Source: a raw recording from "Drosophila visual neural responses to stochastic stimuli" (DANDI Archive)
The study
The authors alter ion channel expression in single cell types of the fruit fly motion-detection circuit and ask how the timing of excitatory and inhibitory inputs relates to the speed tuning of the direction-selective T4 (light edges) and T5 (dark edges) cells. T4 receives excitation from Mi1 and Tm3 and inhibition from Mi4 and the amacrine cell CT1.

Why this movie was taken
It is one recording of many, from manipulated and control flies, and was not chosen for what it shows. This living female carries RNAi against the calcium channel cacophony in CT1. T4 and T5 in the optic lobe express GCaMP6f (brighter when calcium rises), imaged by two-photon microscopy (930 nm excitation). Left: fluorescence. Right: dF/F against each pixel's 25th percentile in the clip, black -25.8% to white +521.6%. It covers 0-59.69 s in 195 frames, each averaging 4 raw frames (about 0.31 s), taking the stated 13 Hz as correct; fast events are blurred. Only raw frames 1-780 of 12762 are included. Scale and orientation are not recorded. The session included random gratings, but the stimulus during this clip is not stored. Stored frames appear motion-corrected (black margins, jumps possible); stripes or uniform flicker are probably stray stimulus light.

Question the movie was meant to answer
When, where and how strongly does calcium change in T4 and T5 cells of this fly during the visual session?

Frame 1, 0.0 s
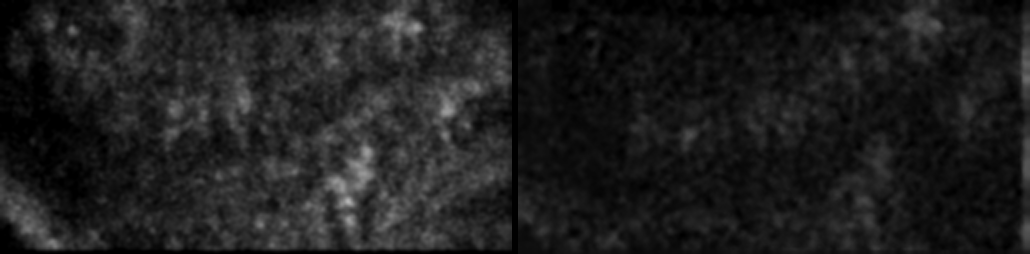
The neurites of T4 and T5, the fly's first strongly direction-selective motion neurons, fill this stretch of optic lobe, probably including their axon terminals in the lobula plate, though the neuropil is not identified. Each cell compares signals from neighbouring points in visual space. In T4, Mi1 and Tm3 supply excitation, while Mi4 and CT1 supply inhibition offset in space and time; T5 makes a parallel computation for dark edges. From other work, preferred motion depolarizes the cell and opens voltage-gated calcium channels, and GCaMP6f reports the resulting calcium rise. Here RNAi targets cacophony in CT1, which should weaken calcium-triggered GABA release from its terminals and so alter the inhibition reaching T4 and T5. This fly alone, without a control or stimulus record, cannot show that effect.

At the start, most of the population is near its low-calcium state: dF/F is close to baseline across most of the neuropil. A few clusters of neurites are modestly elevated, including the small spot in the close-up, perhaps from weak ongoing drive or the tail of an earlier response. Brighter patches in raw fluorescence may simply hold more indicator or more densely packed processes, so they do not by themselves mean activity.

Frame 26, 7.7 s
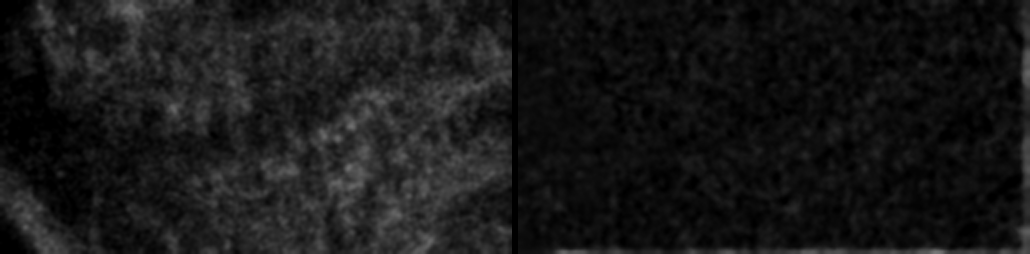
The T4/T5 neurites first finish a brief response, then fall back to their low-calcium state, and the population stays quiet. Calcium is still climbing at 0.3 s: one compact cluster nearer the far side peaks about 4.5-fold above baseline, while the clusters raised at the start already weaken. Its GCaMP6f signal then roughly halves with each frame and is almost gone by 1.5 s; dF/F stays near baseline through 7.7 s, while the dimmer resting fluorescence still outlines the same neuropil. A response that peaks after the clip begins and then ends favours a brief visual drive over ongoing weak drive. The cells were probably repolarizing, with their calcium channels closing and pumps and exchangers clearing calcium, and the loss is fast enough for GCaMP6f.

The long quiet suggests that no effective motion was reaching these cells, perhaps during a blank or static display. Nor does the CT1 knockdown cause visible spontaneous bursts here, but steadily raised calcium would be hidden because baseline is taken from this same clip. The bright strips at the borders come from motion correction.

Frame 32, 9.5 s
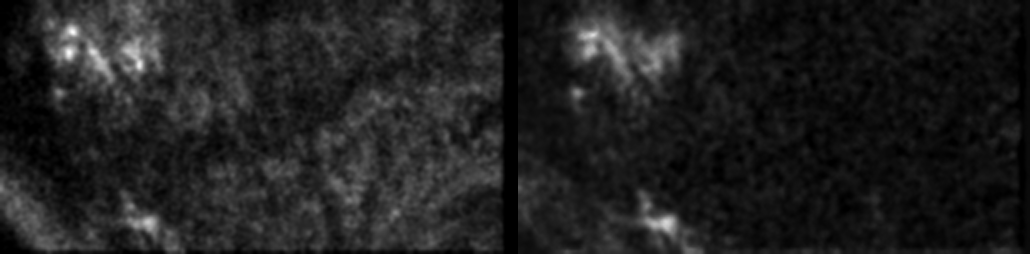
Two separate groups of T4/T5 neurites now break the quiet with a strong calcium rise, while most of the neuropil stays at rest. A faint hint at 8.6 s becomes clear activity by 8.9 s, and GCaMP6f climbs through 9.5 s to several times its resting level. A small tissue shift occurs over these seconds, but it cannot create such bright new signal.

The cells are probably being depolarized by excitatory input, opening their calcium channels. Recruitment is uneven: within the larger group, one cluster leads and a neighbouring cluster with an elongated process follows by 9.2 s, as a weaker patch nearby fades. T4/T5 projections are retinotopic and their terminals are layered by preferred direction, so this pattern fits an edge or grating crossing a limited part of the visual field, or driving only one directional subtype. Without the stimulus record, these cannot be separated. The silent remainder shows that activity is still spatially confined in this CT1-knockdown fly.

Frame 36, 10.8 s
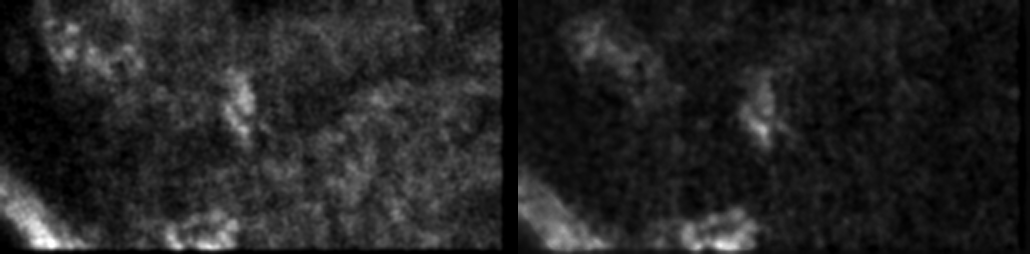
The calcium response is moving through the T4/T5 population, with early cells recovering as others are recruited. The first large group holds its GCaMP6f signal to about 9.8 s, then loses most of it by 10.8 s, as expected if drive ends, calcium channels close and calcium is cleared. In the second group, activity passes to adjoining neurites: the first cluster fades after 9.8 s while its neighbours on one side brighten through 10.5 s. A separate narrow cluster, silent until 10.2 s, appears at 10.5 s and strengthens by 10.8 s, displaced in roughly the same direction.

This ordered handover supports a feature sweeping across the retinotopic map more than a field-wide flash, though the jump to the separate cluster could instead be a second feature. The diagonal band beyond these groups rises almost as a whole from 9.8 s and stays high, so it is probably another layer or bundle of processes with different directional or edge preference. How CT1 knockdown shapes this timing cannot be judged here.

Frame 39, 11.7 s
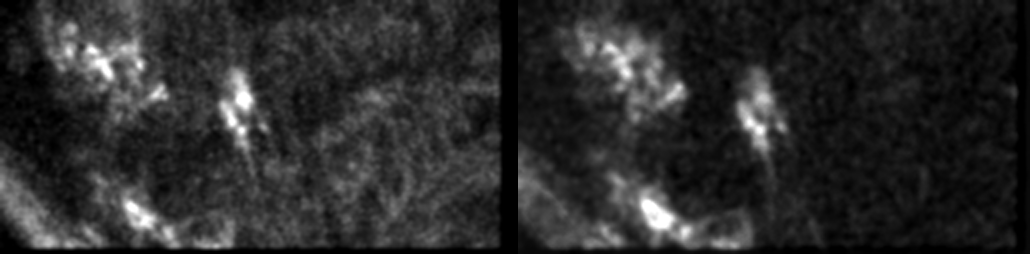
A second wave of calcium is now sweeping through T4/T5 neurites, re-recruiting the large group that had nearly recovered. There, a thin strip at the outer edge brightens first, at 11.1 s; adjoining neurites follow at 11.4 s, and by 11.7 s the activity has moved inward as the edge fades. A parallel handover runs beside the diagonal band: neurites silent at 10.8 s activate at 11.4 s, then a neighbouring cluster becomes the brightest by 11.7 s, while the previously active cluster beyond it declines.

Two groups advancing together in roughly the same direction, about 2 s after the first response, favour a repeating feature such as a moving grating, though a second edge is possible. The narrow cluster stays active and strengthens, its calcium signal now extending into a thin process, so its drive probably continues or has renewed. The band is now losing signal, so its response was prolonged rather than steady. The remaining neuropil stays quiet.

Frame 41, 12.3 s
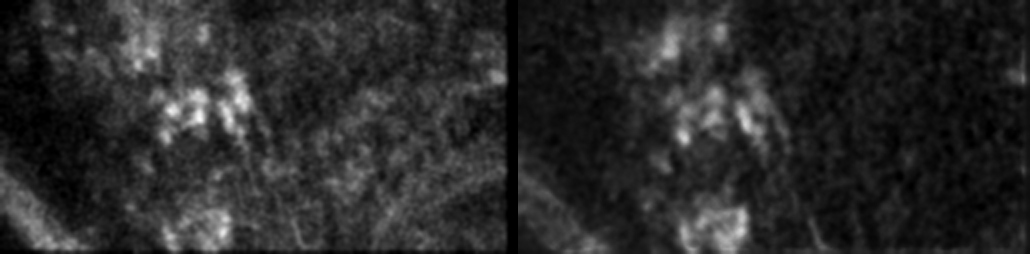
The second calcium wave keeps travelling across the T4/T5 map and now reaches neurites between the large group and the narrow cluster. In the large group, the outer neurites lose GCaMP6f signal by 12.0 s as those on the inner side peak; by 12.3 s these have faded too, and several patches in the previously quiet gap are active. The lower group hands over in the same direction, from its brightest cluster at 11.7 s to its neighbour at 12.0 s and then to a rounded cluster beyond. The narrow cluster stays in place, so tissue shift does not explain this.

Filling the gap strengthens the case for a feature sweeping a continuous retinotopic map, with each cell driven briefly and then clearing calcium. The narrow cluster and diagonal band are waning, so their longer drive is probably ending. Calcium signal also appears along a thin process farther away, perhaps an axon of active cells. A new spot at the far edge is too close to the border to interpret.

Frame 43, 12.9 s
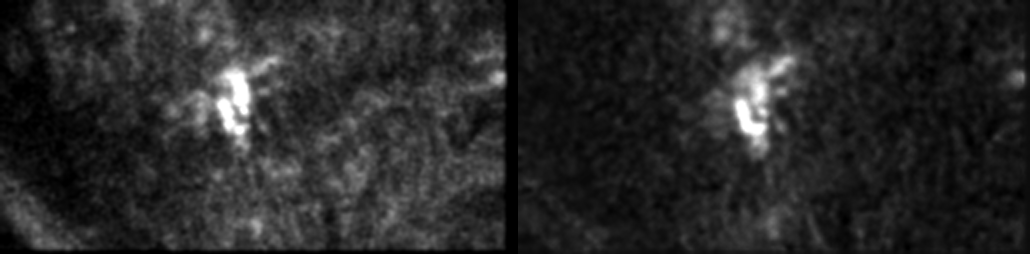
The second wave has now reached the narrow cluster, and the T4/T5 neurites there, which had lost about a third of their signal, show a strong new calcium rise. GCaMP6f climbs sharply by 12.6 s and reaches the top of the display (about fivefold above baseline) by 12.9 s, first in the lower neurites, then in those above. An oblique process beyond them, faint at 12.6 s, is bright at 12.9 s. The dip and recovery within the same neurites fit two separate passes of drive.

Meanwhile the gap neurites fade, and in the large group activity passes to an inner patch that peaks at 12.6 s. Taken together, the second wave has crossed this part of the map in about 1.5 s, each position peaking later the farther it lies from the outer edge. The cluster was first recruited about 1.6 s after the large group, and the second delay is similar, which strengthens the case for a repeating feature such as a grating.

The lower group loses about half of its signal in the first frame and more in the next, and the diagonal band dims alongside it, probably because drive has ended and calcium is being cleared.

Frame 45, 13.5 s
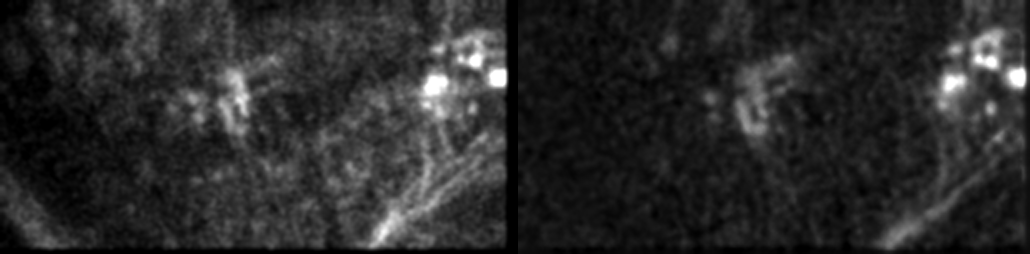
A new set of T4/T5 neurites at the far edge is taking over as the narrow cluster recovers. In the narrow cluster, GCaMP6f drops steeply by 13.2 s, while the oblique process holds its signal before fading by 13.5 s. Drive has probably passed, leaving calcium to be cleared.

The far-edge spot I had set aside now looks real. It brightens at 13.2 s along with a ring-shaped group and a fainter cluster further inward, and by 13.5 s several of these reach the top of the display. Such compact profiles could be swollen terminals, with the ring perhaps neurites around an unlabelled core or a cell body with a dim nucleus.

A fan of thin processes below also gains a weaker signal, probably axons carrying calcium during the same response, though a small focus shift could contribute. The group is separated from the narrow cluster by quiet tissue and recruits inward from the edge, so it may be another part of the map or a different layer rather than a simple continuation of the wave.

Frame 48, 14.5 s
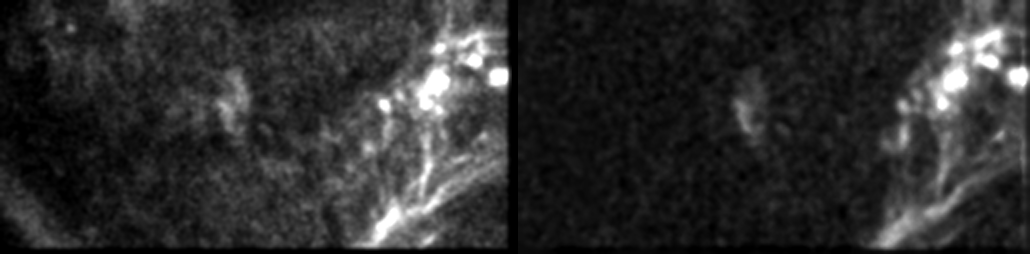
The far-edge T4/T5 group keeps its calcium high while recruiting more neurites inward, toward the narrow cluster. The first compact profiles stay near the top of the display throughout, and the ring strengthens by 13.8 s. An isolated small profile beneath them fades by 14.2 s, so this is not a uniform plateau. By 14.5 s the profiles flanking the main cluster have brightened strongly, and a chain of smaller ones beyond, nearly silent before, has become active. The narrow cluster keeps only a weak, declining signal.

This high signal outlasts the brief responses of the earlier wave. Drive may be continuing, or larger profiles may clear calcium more slowly. The advance appears to run against the earlier wave, which favours a separate map or layer; known map inversion between medulla and lobula complex could explain it, but only as a guess.

The converging thin processes also gain signal at 14.5 s, probably as axons or connecting neurites of the active cells, though a slight focus change could add to this abrupt step.

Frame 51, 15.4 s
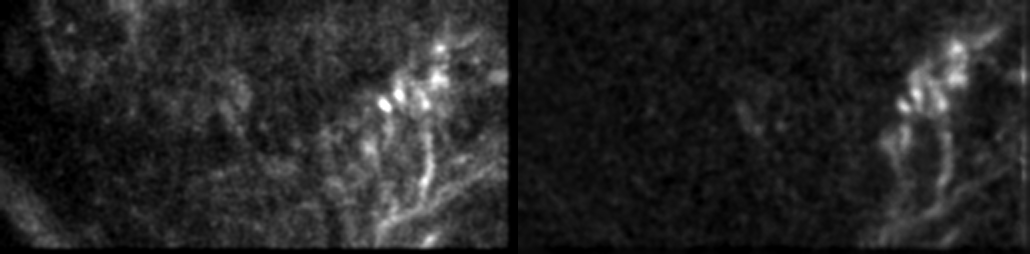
The far-edge T4/T5 group is now handing its activity inward, with its first-recruited neurites recovering while later ones peak. The outermost profile and the lower arm of the ring start to lose GCaMP6f signal by 14.8 s and fall steeply by 15.1 s, as does the large central profile. Over the same time the inner chain brightens, peaking around 14.8-15.1 s and still clearly active at 15.4 s. Drive to the outer cells has probably ended, leaving calcium to be cleared, so their long high signal was a prolonged response that does end.

The ring's arms decay separately, the upper outlasting the lower, which favours distinct neurites around an unlabelled gap over the cell body I suggested.

A thin process leading from the inner neurites gains signal and holds it, while the bundle it joins dims. The bundle may carry axons of the recovering cells, although a slight focus shift could contribute. The narrow cluster is almost back at rest, and no third wave has followed it there.

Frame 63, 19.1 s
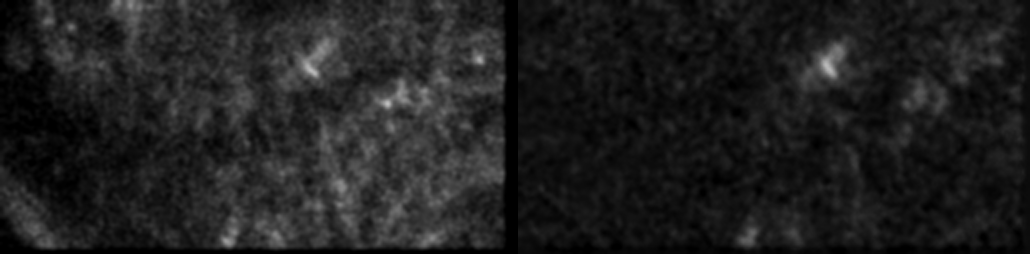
The far-edge T4/T5 group finishes recovering from the outside inward while activity starts up again between it and the narrow cluster. The outer neurites lose most of their GCaMP6f signal by 16.0 s and the next inward arm by 16.6 s, but an inner pair stays bright until 17.8 s and is only faint from 18.5 s. The thin processes follow the same order: the one below the arm dims first, the one below the innermost neurites by 17.8 s, so each probably belongs to the neurites above it. The pair holds a plateau from 16.3 to 17.5 s, even brightening slightly at its end, and then falls within about a second. Slow clearance alone would give a steady decline, so drive to these cells probably continued; weakened CT1 inhibition could contribute, but this cannot be tested here.

At 17.8 s, weak calcium appears together in the narrow cluster and in oblique neurites beyond it. By 19.1 s it has faded in the narrow cluster while the oblique neurites keep strengthening to more than threefold above baseline. The two start within one frame of each other, so this need not be the earlier wave's sweep repeated. Coming about 5 s after that cluster's last response, rather than 2 s, it is probably a new motion episode. A small separate group also activates near the lower border at 18.5 s.

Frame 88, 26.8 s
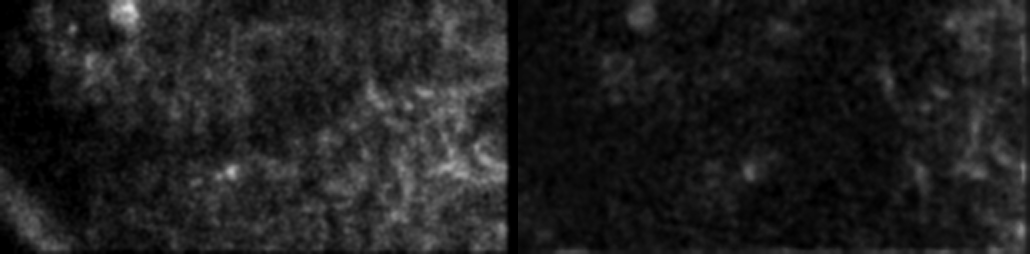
The T4/T5 population winds down one response, falls nearly silent, then activates a different part of the map, starting at its outer edge. The oblique neurites peak near 19.4-20.0 s and are almost at rest by 21.5 s, leaving only faint patches. From 22.5 s a small pair of compact profiles is active elsewhere, with a weak signal in a thin process above them. A cluster at the outer edge switches on between 23.7 and 24.0 s, a second cluster inward of it, at the top of that process, by 24.3 s, and a ring-shaped set beyond by 24.6 s, while rounded profiles near the lower border are active too. The ring is first to fade, by 25.2 s, and the outer cluster lasts longest, to about 26.2 s.

The inward order of recruitment suggests a new motion episode. The outer cells were first on and last off, however, which a single passing feature would not produce, so their drive was probably longer. A weak far-side response accompanies this at 24.9 s.

A round profile at the upper border brightens from 24.6 s, peaks by 25.8 s and declines only slowly, as might a cell body with slower calcium. At 26.8 s thin processes and curved neurites on the far side gain modest GCaMP6f signal within one frame. Labelled structure elsewhere keeps its pattern, which favours a response, though a focus shift on that side may contribute.

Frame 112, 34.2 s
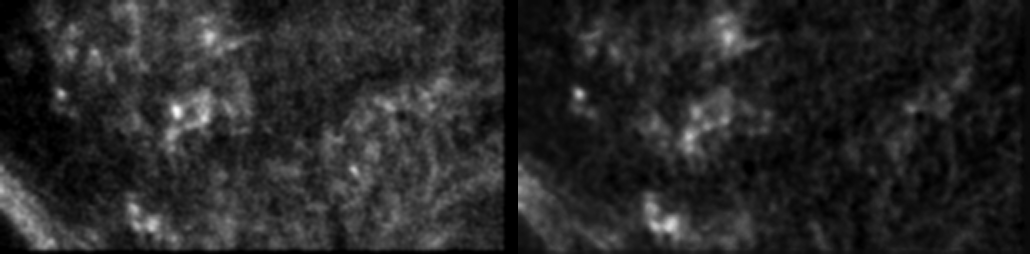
The T4/T5 population returns to almost complete rest, then is driven strongly, first on the far side and then across the rest of the map. The modest far-side signal at 26.8 s fades over one to two seconds, a few compact profiles there lasting until 28.0 s, and a short neurite near the diagonal band lights up briefly at 29.2 s. From about 31 to 32.3 s dF/F is near baseline throughout, so drive had probably stopped and calcium was cleared.

At 32.6 s the outermost far-edge neurites activate; by 32.9 s they reach the top of the display, with weaker signal in the fan of processes below, probably their axons. Activity then passes inward along the chain through 33.5 s as the outer cells recover. The active neurites closely match those of 13.5-15.4 s, in the same order, yet each now stays above half its peak for about 0.6 s instead of nearly 2 s. The longer response was therefore probably longer drive rather than slow calcium clearance in these cells.

Before the chain is silent, an isolated profile near the outer edge and the lower-border group respond at 33.5-33.8 s, central neurites by 33.8 s and an upper group by 34.2 s, and the diagonal band rises from 33.8 s. New motion is probably driving different map regions or directional subtypes in turn.

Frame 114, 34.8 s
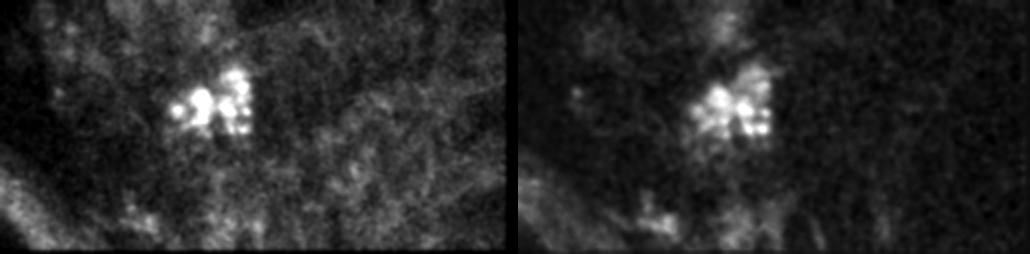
The central group of T4/T5 neurites is now strongly driven, while several groups active at 34.2 s are already recovering. By 34.5 s, calcium has risen in its inner profiles and in a ring-like set on the group's far side that was nearly silent before. By 34.8 s many of these reach the top of the display, as the outer tail of the same group fades. Near the lower border, the active cluster dims while its far-side neighbours brighten. Both groups therefore shift toward the far side over this half second, which would fit a feature crossing the retinotopic map, although two steps are too few to establish a sweep.

The compact profiles keep their places as they brighten, so calcium entry explains this better than a focus change; they may be swollen terminals. The upper group and the small isolated profile lose signal, and the weakly active far-side neurites return to baseline, probably because their drive has passed. The central response has not yet visibly peaked, so its duration remains unknown.

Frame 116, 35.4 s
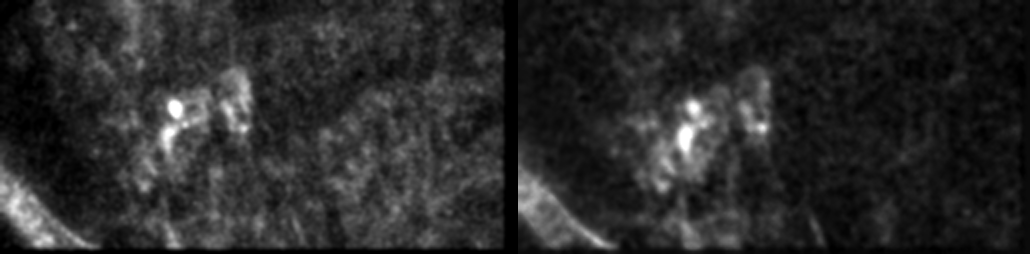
Calcium activity within the central T4/T5 group is now moving back toward the outer edge and the diagonal band, and most of the group has peaked and is recovering. The far-side ring-like set loses about a quarter of its GCaMP6f signal by 35.1 s, while the round profile at the opposite end and the neurites below it reach the top of the display. By 35.4 s only that profile and one short neurite remain strongly active, and weaker signal has appeared in neurites farther along. The round profile keeps its place throughout, so this handover is not tissue drift.

The shift toward the far side thus lasted about half a second, and the active front now travels the other way. The stimulus may have reversed, or differently tuned T4/T5 subtypes may be responding in turn.

The small lower-border cluster loses more than half of its signal by 35.4 s, and a process beside it brightens briefly. The diagonal band rises further, most sharply along its inner edge. The quiet far-side neuropil keeps its labelled pattern over the same frames, so a focus shift is an unlikely cause.

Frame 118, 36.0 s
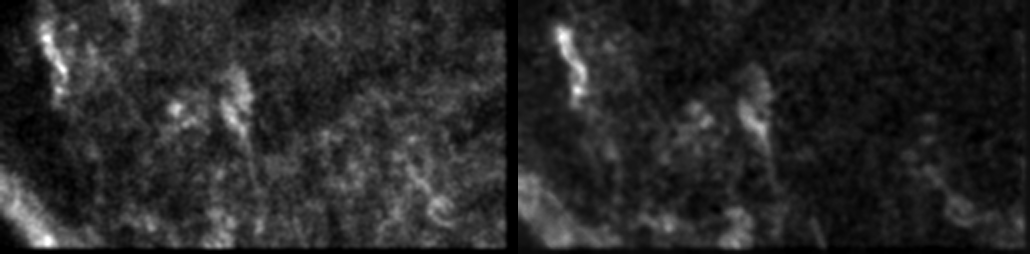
Calcium activity is leaving the central T4/T5 group and reaching the outer edge of the map, continuing the handover toward the diagonal band. The central profiles lose most of their GCaMP6f signal by 35.7 s, while scattered neurites between them and the edge become moderately active. By 36.0 s those have faded and a narrow strip at the edge is strongly active; only a small spot near its lower end was lit one frame earlier. Such a steep rise suggests nearly synchronous drive to neighbouring neurites.

This outward order is opposite to the inward sweep from an edge strip at 11.1-11.7 s, and the strip now active largely matches that earlier one in place and shape. Cells at one place in the map thus take part in sweeps of both orders. The feature may now be moving the other way, with intermingled subtypes of opposite preference answering in turn.

The ring-like set, which had lost nearly half its signal, steadies with its lower arm strengthened, and the process below it, perhaps its axon, becomes active. The diagonal band dims slightly. Curved far-side neurites gain weak signal, but a focus shift may contribute there.

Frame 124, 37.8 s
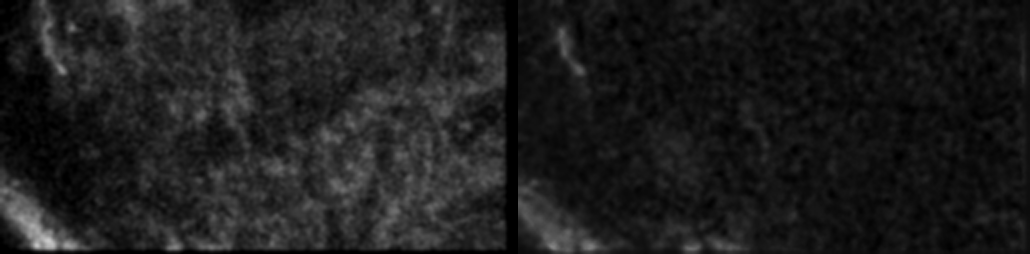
The T4/T5 population finishes this response at the edge of the map and returns almost to rest. Within the edge strip, activity passes along its length: the lower tip, the first part lit, has largely faded by 36.3 s, while the upper part reaches the top of the display and stays there through 36.6 s. GCaMP6f then falls over about a second, leaving only a faint trace at 37.8 s. That gradual decay fits drive ending and calcium being cleared at the indicator's pace. No neighbouring neurites take over, consistent with the feature leaving the imaged part of the map or the motion stopping.

The ring-like set declines more slowly, its lower arm and process outlasting the upper part. The lower-border group holds its signal to about 36.9 s before fading. The diagonal band recovers from its dip at 36.0 s, then dims with the others. The near-synchronous final decline suggests that drive stopped broadly. The curved far-side neurites lose their signal by 36.9 s, though focus may contribute because their resting outline also disappears.

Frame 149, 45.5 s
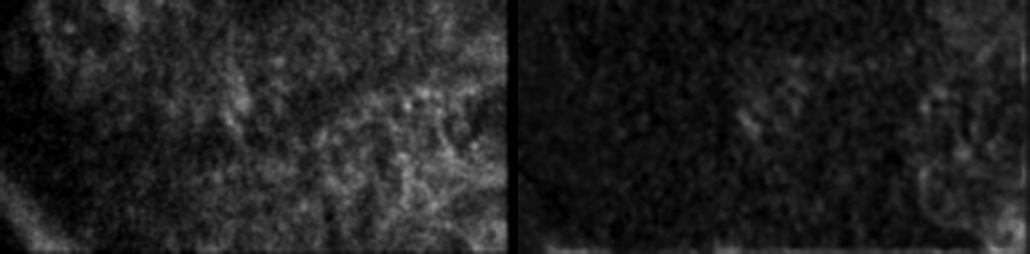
The T4/T5 population completes its recovery, rests for several seconds, then responds weakly in small, scattered sets of neurites. By 39.1 s the edge strip and diagonal band have lost nearly all their extra GCaMP6f signal, and the neuropil stays close to baseline through 41.8 s, so effective drive had probably stopped.

At 42.5 s a short far-side process gains modest calcium, joined at 42.8-43.4 s by V-shaped neurites at the near margin of the far-side fan. As these quieten, a compact pair higher in the map becomes active from 44.0 s, and neurites of the narrow cluster, nearer the map centre, join it by 44.6 s at about twice above baseline. Both sets have dimmed by 45.5 s. These local responses fall well short of the earlier peaks, suggesting weak or poorly matched motion, and they involve too few cells to establish a sweep.

A set of fine, branched far-side processes, with the curved neurites among them, also brightens from 44.9 s, peaks at 45.2 s and is already weakening at 45.5 s. Their outlines sharpen as at 26.8 s. Labelled structure in the rest of the field keeps its pattern, so a calcium rise in thin processes is plausible, but a focus shift limited to that side remains possible.

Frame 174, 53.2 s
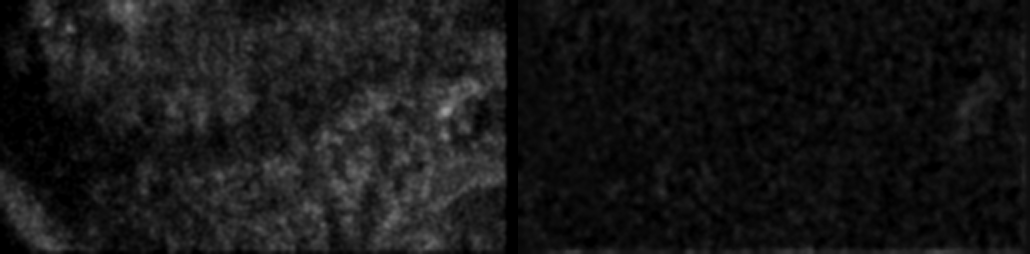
The T4/T5 population goes from weak, scattered activity to a strong calcium sweep that runs outward across the map, then returns to rest. The narrow cluster is driven again at 46.8-47.1 s; neurites beyond it peak at 47.4 s, those farther out at 47.7 s, and compact neurites near the outer edge reach the top of the display at 48.0 s and hold it until 48.6 s as the ones behind them fade. Each position peaks later the closer it lies to the outer edge. This is the outward order of 34.8-36.3 s and the reverse of 11.1-12.9 s, as expected if a feature crosses the retinotopic map in that direction. The diagonal band and most of the lower-border group stay near rest, so they do not simply follow central activity.

A far-side cluster active from 46.8 s keeps its place until 48.9 s, and activity then passes to compact profiles nearer that border at 49.2 s, so this region does not join the sweep. A further cluster near the outer edge responds at about 50.2 s and fades by 51.4 s. From 51.7 s calcium is near baseline, so drive had probably stopped.

A few far-side neurites brighten briefly at 52.6 s, to about 1.5-fold above baseline, and are fading at 53.2 s. The labelled structure around them keeps its pattern, so a small isolated response is more likely than a focus shift.

